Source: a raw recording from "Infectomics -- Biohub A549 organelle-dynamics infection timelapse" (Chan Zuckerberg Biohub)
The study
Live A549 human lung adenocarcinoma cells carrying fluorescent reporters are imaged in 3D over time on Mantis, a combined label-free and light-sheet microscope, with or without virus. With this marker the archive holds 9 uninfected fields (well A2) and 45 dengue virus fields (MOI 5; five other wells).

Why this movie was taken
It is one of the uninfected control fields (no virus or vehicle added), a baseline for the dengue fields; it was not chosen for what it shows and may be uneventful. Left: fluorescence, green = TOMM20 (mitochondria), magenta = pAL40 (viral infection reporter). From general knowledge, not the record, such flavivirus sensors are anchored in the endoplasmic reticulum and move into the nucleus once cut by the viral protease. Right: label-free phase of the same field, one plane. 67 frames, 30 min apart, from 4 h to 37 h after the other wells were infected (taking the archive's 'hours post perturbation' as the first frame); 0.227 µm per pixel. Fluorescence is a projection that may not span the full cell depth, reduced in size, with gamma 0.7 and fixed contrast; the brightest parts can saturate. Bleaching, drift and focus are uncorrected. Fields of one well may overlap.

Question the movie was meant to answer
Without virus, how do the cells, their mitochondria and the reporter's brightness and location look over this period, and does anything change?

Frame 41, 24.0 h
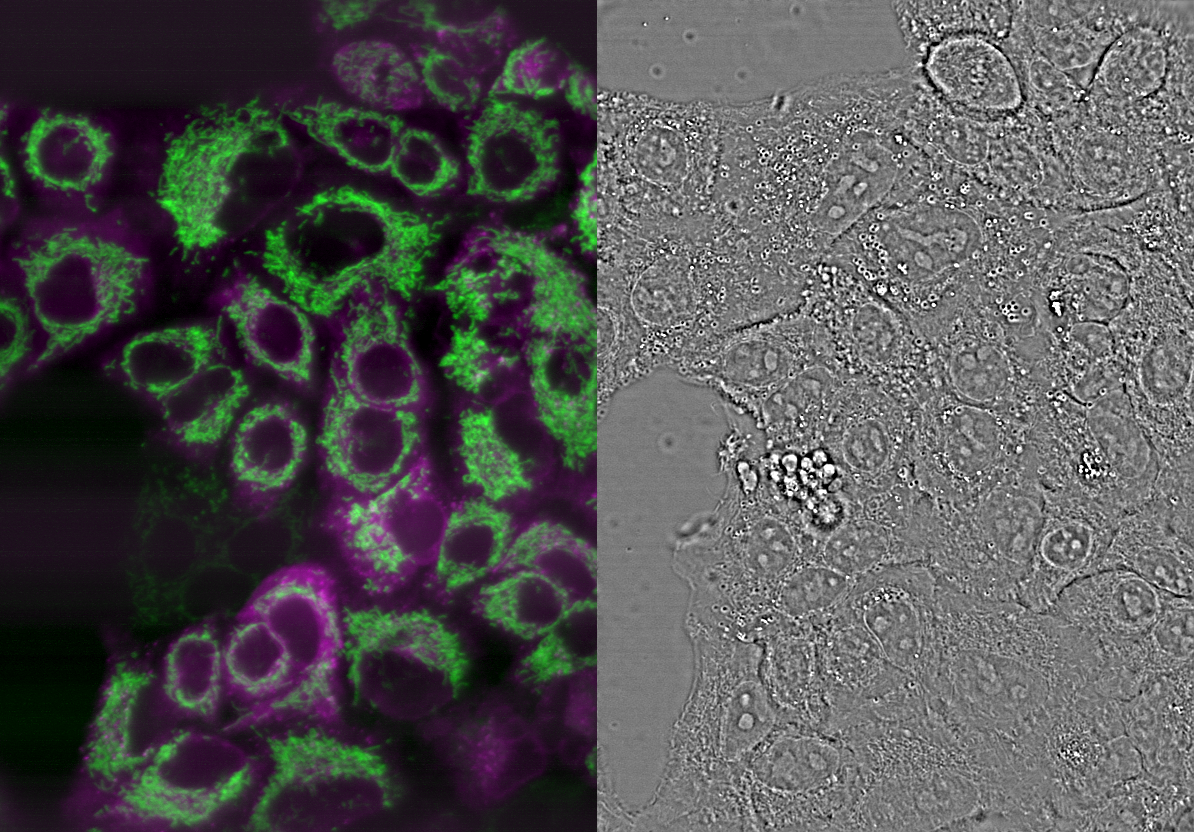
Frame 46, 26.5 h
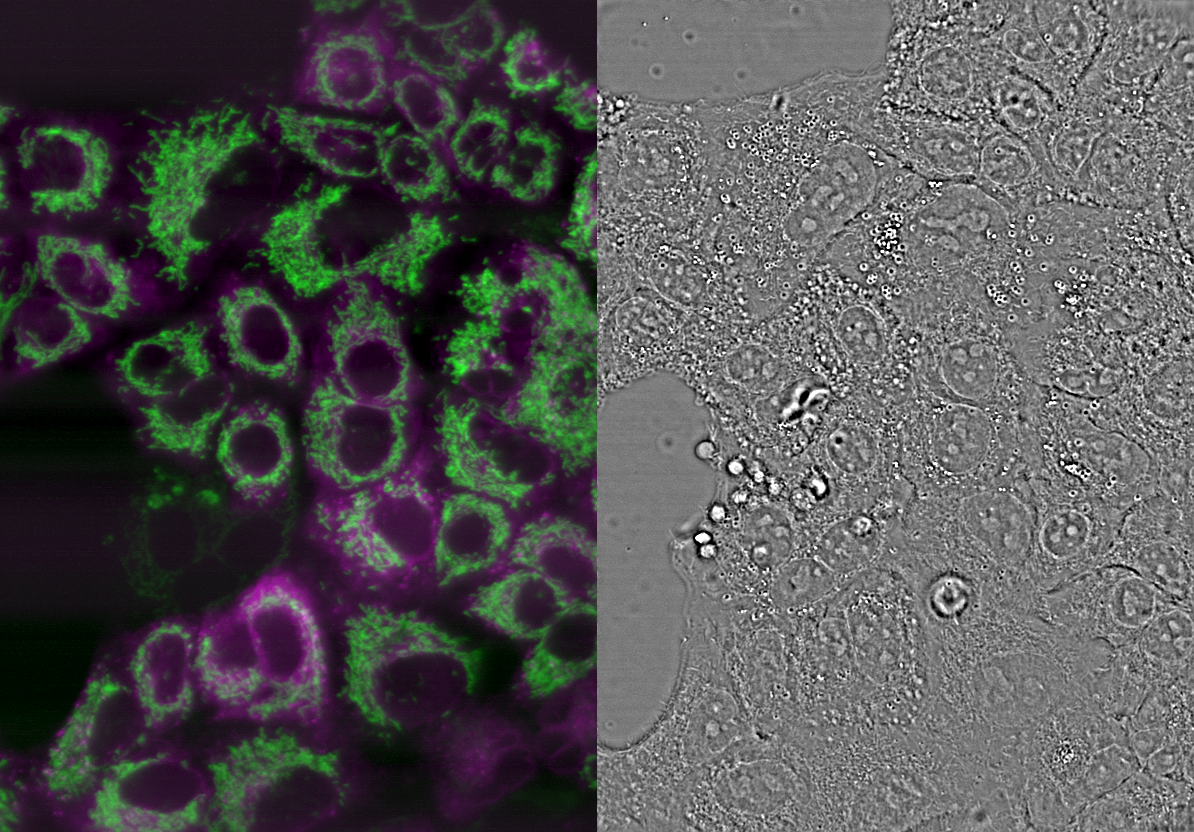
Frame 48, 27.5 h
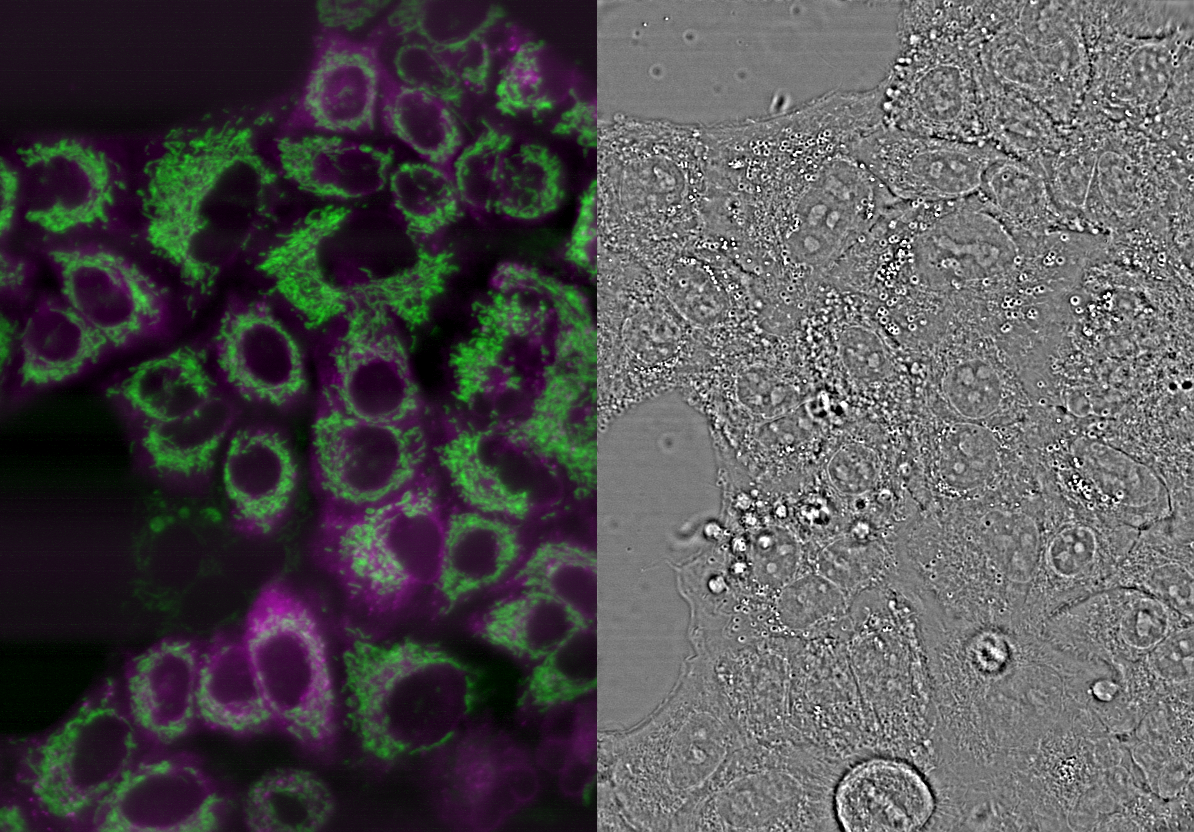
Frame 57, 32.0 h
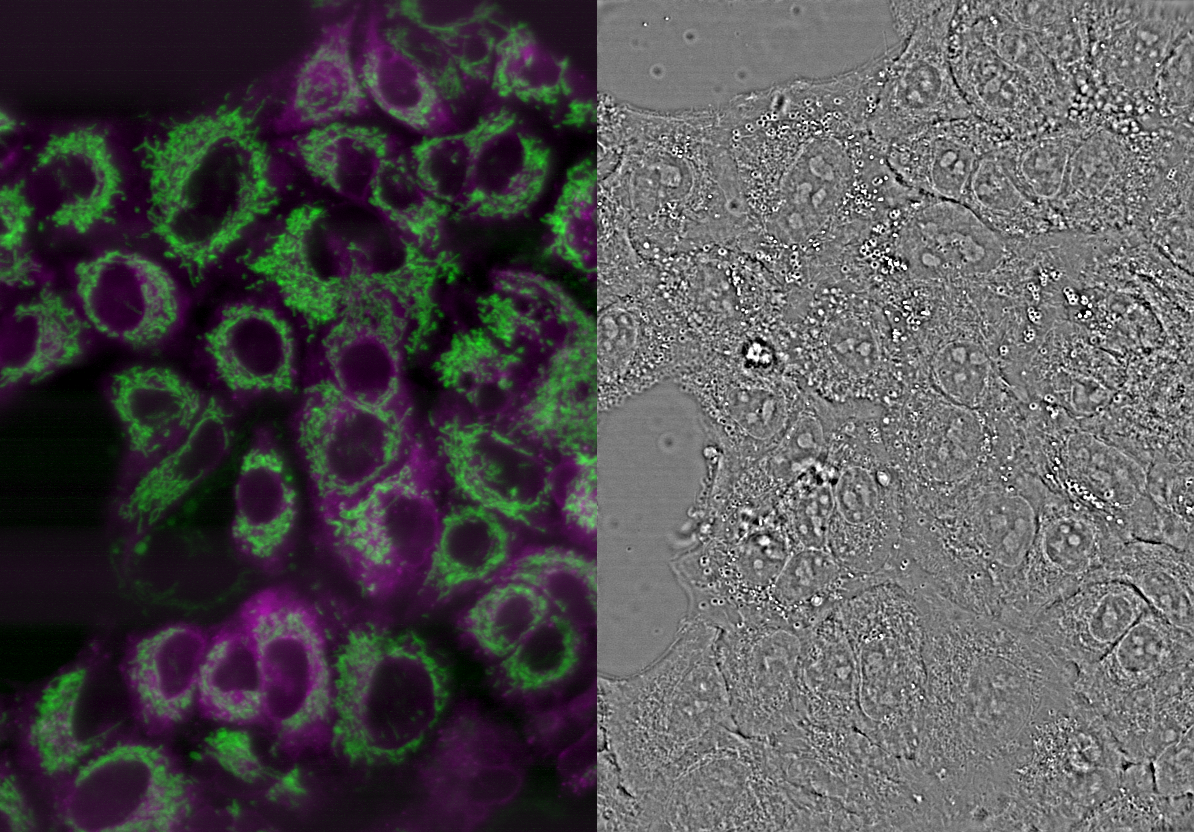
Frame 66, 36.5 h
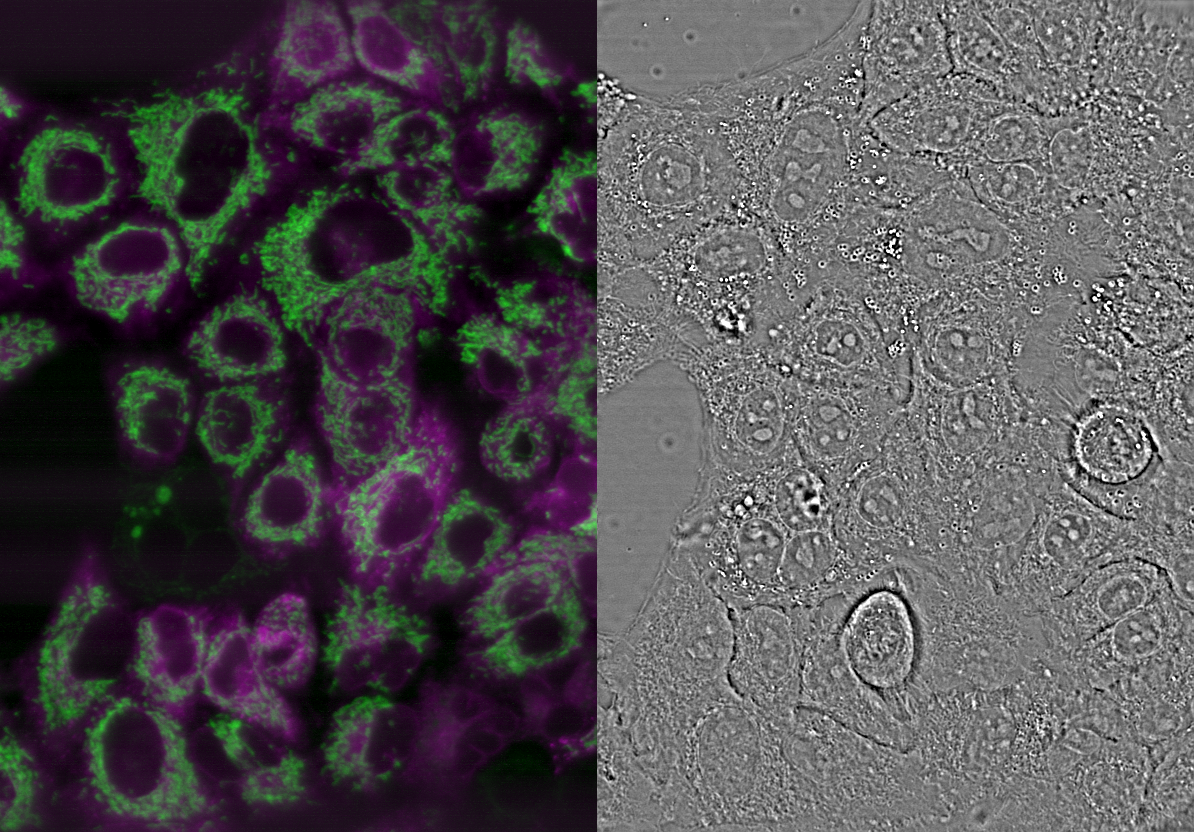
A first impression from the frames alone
A neighbouring cell's tip coincides with the place where the large cell's mitochondrial cup splits. From about 26.5 h the column cell draws out a tapered top filled with parallel TOMM20 threads that points at the large cell. At 30–31 h, when the large cell's cup parts into two flanking masses, this tip lies in the split. By 33–34 h the tip is blunter and the masses have rejoined. The notes explain the split as the large cell's own nuclear movement or transport. Inference: the neighbour may wedge under or over the large cell and displace its organelles, so part of the ring, crescent and cup switching in a crowded sheet could be imposed from outside. A chance overlap in the projection is the main alternative.

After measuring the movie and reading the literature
Neighbour's tip sits where mitochondrial ring splits
In one pair of uninfected cells, a neighbour's tapered end lies in the projected image exactly where a large cell's band of mitochondria parts for about two hours, but nothing measured shows that the neighbour caused the parting.

First, what could not be tested or came out against the idea. Whether the neighbour truly pushes needs optical sections, which are absent. Whether gaps follow neighbour tips in general needs many contacts; there is 1 event in 1 pair of cells, and 0 of 4 other uninfected fields sampled by eye showed another. The band's continuity does not correlate with reporter overlap (Spearman -0.03, p 0.86), nor with nuclear distance (0.25, p 0.17).

What is seen. The large flat cell has bright mitochondria; the column cell below has dimmer mitochondria and more reporter. The column cell's cone of threads aims at the large cell from frame 28, is full by 36-38 and touches the ring by 42-43, earlier than first described. The large cell's lower band thins from about frame 43, is crossed by a fine strand at 51, and is parted at 53-56 with the cone in the gap. It is whole again at 59-66. The gap and the neighbour lie in nearly the same direction.

From frame 53, reporter over the lower nucleus rises from about 0.1 to about 0.5 of the neighbour's cytoplasmic level, while the upper half of the same nucleus does not rise. In phase the nucleus looks whole, so the material is probably above or below it. It may be the neighbour, or the large cell's own cytoplasm in a groove.

What argues each way. For wedging: contact comes before full parting, and thread-like signal over the nucleus appears with the split (53-57) and has nearly gone by 60. Against: thinning starts about ten frames before the overlap step; at 59 threads are still over the nucleus yet the band is refilled; reporter overlap outlasts the split; the same cell opened far wider elsewhere at frames 28-41 without such a tip; a cup in 001002 opens and closes alone; overlap in 001001 gives no split.

Projection: a flattened stack can put two separate planes on top of each other, so the apparent contact could arise from it. Stage jumps at 47-59, perhaps with focus shifts, could alter which planes show, though thinning precedes them.

My reading: ordinary nuclear and organelle movement is most likely (about 55%), wedging about 25%. Cell overlap in epithelial sheets is known (PMC8784505), as is one cell deforming another's nucleus (PMC4800500). Only the displacement of a neighbour's mitochondria would be new, and it is untested.

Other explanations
1. Neighbour wedges over or under and parts the band (about 25%). For: contact before full parting; band concave above the tip at 40-42; threads over the nucleus at 53-57; cone blunts as the band refills. Against: no correlation of band with reporter overlap; thinning ten frames before the overlap step; frame 59 has threads over the nucleus (0.07) with a refilled band (0.54); overlap without a split in 001001 frames 38-46.
2. Projection coincidence, cells in separate planes without interaction (about 15%). For: phase nucleus looks whole at 50-55. Against: prolonged contact and matched direction.
3. Focus or stage shift changing the planes projected (about 5% as whole cause; it may contribute). For: jumps at 47-59. Against: thinning precedes them.
A side issue, not a rival for the split: the reporter notch may be the large cell's own nuclear groove, since this nucleus had another concavity near frame 12 and other nuclei are notched. If so, its persistence no longer counts against wedging.

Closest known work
Nearest opened: PMC8784505 (passages), cryptic lamellipodia beneath neighbours in migrating MDCK sheets, with overlap measured in mixed-colour cells. Same: an epithelial cell overlapping its neighbour. Differs: no displacement of the neighbour's mitochondria in the passages read.
PMC4800500 (opened, passages): T cells under endothelium push and deform endothelial nuclei, mainly after lamin A knockdown. Same: one cell mechanically shifts another's organelle. Differs: leukocyte and endothelium, nucleus only.
PMC4377574 (abstract only): invadopodia indent the cell's own nucleus.
Left as new: only the idea that a neighbour parts another cell's mitochondrial ring, which is untested here; not found in limited searches.

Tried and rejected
Automatic tracking of the large nucleus slipped to another cell; centres set by eye and tested with nine shifts of 6 px. The box measure of band thickness shrinks as nuclei approach, so the polar bottleneck was preferred. Band versus overlap correlation, run after the first draft, found nothing, and so weakens both wedging and any simple overlap account. Tip position itself was read by eye because the two cells' green signals mix. Field-overlap matching gave no correlation above 0.29, without a positive control. Not possible here: z-stack, membrane marker, a count over many contacts.

